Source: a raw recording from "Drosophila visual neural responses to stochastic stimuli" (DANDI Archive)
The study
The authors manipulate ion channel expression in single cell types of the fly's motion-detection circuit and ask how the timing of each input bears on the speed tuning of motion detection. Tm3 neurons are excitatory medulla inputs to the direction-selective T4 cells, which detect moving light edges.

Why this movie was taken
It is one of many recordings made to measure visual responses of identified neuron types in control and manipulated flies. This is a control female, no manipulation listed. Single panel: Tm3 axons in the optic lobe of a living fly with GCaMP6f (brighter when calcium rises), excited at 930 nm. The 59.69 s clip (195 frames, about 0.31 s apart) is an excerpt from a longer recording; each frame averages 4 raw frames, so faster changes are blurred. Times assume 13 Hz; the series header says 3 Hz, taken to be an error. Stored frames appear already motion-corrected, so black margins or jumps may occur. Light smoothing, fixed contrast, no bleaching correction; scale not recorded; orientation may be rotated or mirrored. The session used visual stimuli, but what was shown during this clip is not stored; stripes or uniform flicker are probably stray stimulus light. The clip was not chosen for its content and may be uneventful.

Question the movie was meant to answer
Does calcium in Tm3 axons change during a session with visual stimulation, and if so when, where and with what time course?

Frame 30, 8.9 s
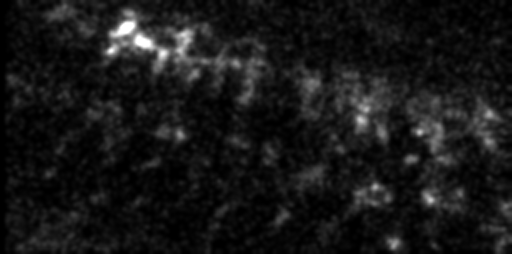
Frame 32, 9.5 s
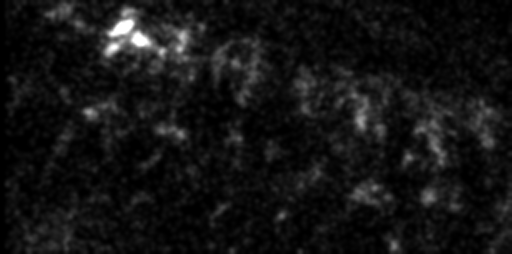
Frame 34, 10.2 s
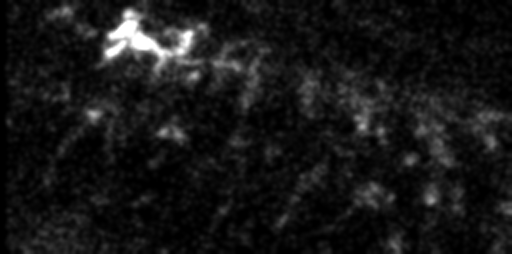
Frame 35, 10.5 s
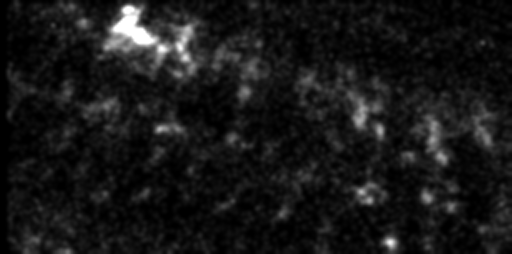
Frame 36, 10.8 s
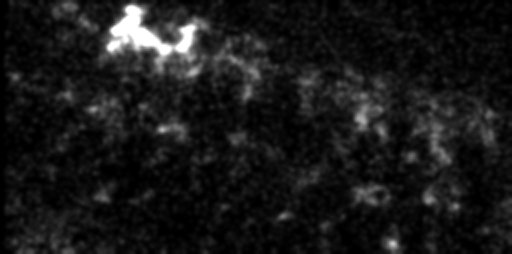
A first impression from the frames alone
One small Tm3 arbor group holds very high calcium for 4-5 s while neighbouring columns barely respond. Seen: the group brightens more than twofold within one averaged frame at 8.9 s, its main swellings stay at the top of the display range until about 14 s, and it is at baseline by 16-17 s. The same branches were visible but faint before and after, so focus or high resting indicator alone cannot explain it. Established: Tm3 is described as transient to a full-field brightness step (PMC6845231). Inference: one cell or a few received a sustained local drive such as continuing motion or flicker, became transiently hyperexcitable, or belong to an off-target cell type in the driver line. The small group size and full recovery make this the most unusual event in the clip.

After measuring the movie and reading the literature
One fly neuron cluster lights up for 5 seconds
In one fly, a small cluster of visual nerve endings stayed intensely active for about five seconds while its neighbours barely reacted; the timing fits a hidden 10-second rhythm in the recording, so a visual stimulus probably triggered it, but the stimulus itself and the reason only this cluster reacted are untested.

What cannot be tested comes first: no stimulus log exists here and the source paper could not be read, so cause and mechanism are inference. The count is one sustained bout of one arbor group in one fly.

Seen: Tm3 neurons carry light increments to the fly's motion detectors. At 8.9 s six branch regions of one connected group brighten within one averaged frame, average 1.7-5.1 times resting signal above rest over about five seconds, and return near baseline by 16 s. Eleven reference structures change by -0.09 to 0.45. Processes just below the group rise too (0.7-1.6), so the active unit is larger than the two swellings. The swellings' flat top is display clipping; less-clipped branches dip and peak. Averaging four frames cannot make a five-second event, and the same branches are visible beforehand. Three of 16 bout frames are shifted by more than 1 px, at most 2.15, too little to explain the rise.

The clip also contains a rhythm. A clock fitted to other columns after both bright events predicts onsets at frames 30.0 and 62.5; the group responds at 30 and 62. Four of five other flies give 32.5-33 frames. Limits: the fit here is just above chance (0.170 against 0.153), and near-best clocks place the onset between 25.5 and 33.5. Only 2 of 7 on-phase windows contain a group response. I put stimulus-evoked timing at about 85%.

Why only this group? A fixed higher gain fails, since it is silent in five windows while 8-15 of 48 right-hand regions respond modestly in each of the five epochs counted. A pattern falling strongly on these receptive fields is the simplest account, at about 50%: Tm3 voltage follows luminance in mapped receptive fields (PMC8891015), and in control rec_15982605 10 of 118 regions show strong local responses for 8-13 averaged frames. Against it, none of those lasts 16 frames, that movie lacks the rhythm, and in the four flies that have it the one-epoch test finds 0/93, 0/71, 2/100 and 0/116 regions, against 9/85 here. Temporary high excitability, an off-target cell and a chance spontaneous bout remain open.

The nearest paper opened, PMC6845231, reports transient Tm3 responses to uniform 5 s flashes; there is no conflict, because patterned or flickering stimuli need not give transients. What is left as new is a single descriptive case. The deciding test is the stimulus log with the full 11,369-frame recording: does the same pattern drive the same group again?

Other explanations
(1) Temporary hyperexcitability or gain change of one or a few Tm3 cells, perhaps set off by stimulus onset: about 25%. For: silent, huge, brief, silent; absent from the four other flies with the rhythm. Against: no evidence that the stimulus was equal across epochs; the whole field also changed at 18.8 s. Test needed: repeats of the same stimulus; cannot be run. (2) Off-target or unusually labelled cell: about 12%. For: connected lateral branches with their own behaviour. Against: resting brightness and shape like neighbouring arbors. Test needed: driver expression; cannot be run. (3) Spontaneous bout that happened to match the phase: about 10%, raised because near-best clocks allow onsets from 25.5 to 33.5. Against: second response on the next cycle together with the rest of the field, duration equal to the on-phase. (4) Focus, motion or display artefact: under 3%. Against: branches visible before, rest of image unchanged, unsaturated branches also rise. For: 3 of 16 bout frames shifted by more than 1 px, too little for a threefold to sixfold rise. (5) Stray light: under 1%; the dark corner changes by a few raw units.

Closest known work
Nearest: PMC6845231 (opened as passages). Same: Tm3, GCaMP6f, 5 s visual stimulus. Differs: uniform flashes, transient response, means over ROIs and flies. Left as new: a single case of one Tm3 arbor group highly active through one roughly 5 s on-phase and silent in most others. PMC8891015 (opened as passages): Tm3 voltage correlates with luminance in noise-mapped receptive fields. Same: local drive. Differs: patch recordings, no isolated bout. PMC6823504 (opened as passages): similar 13 Hz imaging with stochastic stimuli, but in Mi1; method only. PMC13211874 (opened): word Tm3 not found. PMC12672718 (not opened; abstract): model of sustained and transient optic-lobe dynamics.

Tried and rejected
Artefacts: averaging four raw frames blurs times to about 0.3 s and hides faster modulation but cannot create a 5 s bout; the single optical plane (not a projection) leaves out-of-plane parts of the cell unseen; the one-minute excerpt means that rarity cannot be judged; display clipping creates the flat top. Fixed higher gain rejected. Progressive bleaching or damage rejected: silent in the partial first window, resting level recovers. Shared fast modulation between group and field: change correlations 0.14-0.36 over 17 frames against 0.12-0.19 in other frames; not used. A 10 s clock in rec_15982605 failed (score 0.07, below null 0.092; lag-32 r -0.28), so its 37/118 'one-epoch' ROIs are not counted. Earlier wording that others respond in every epoch is narrowed: only 8-15 of 48 right-hand ROIs exceed 0.3 in any one epoch.

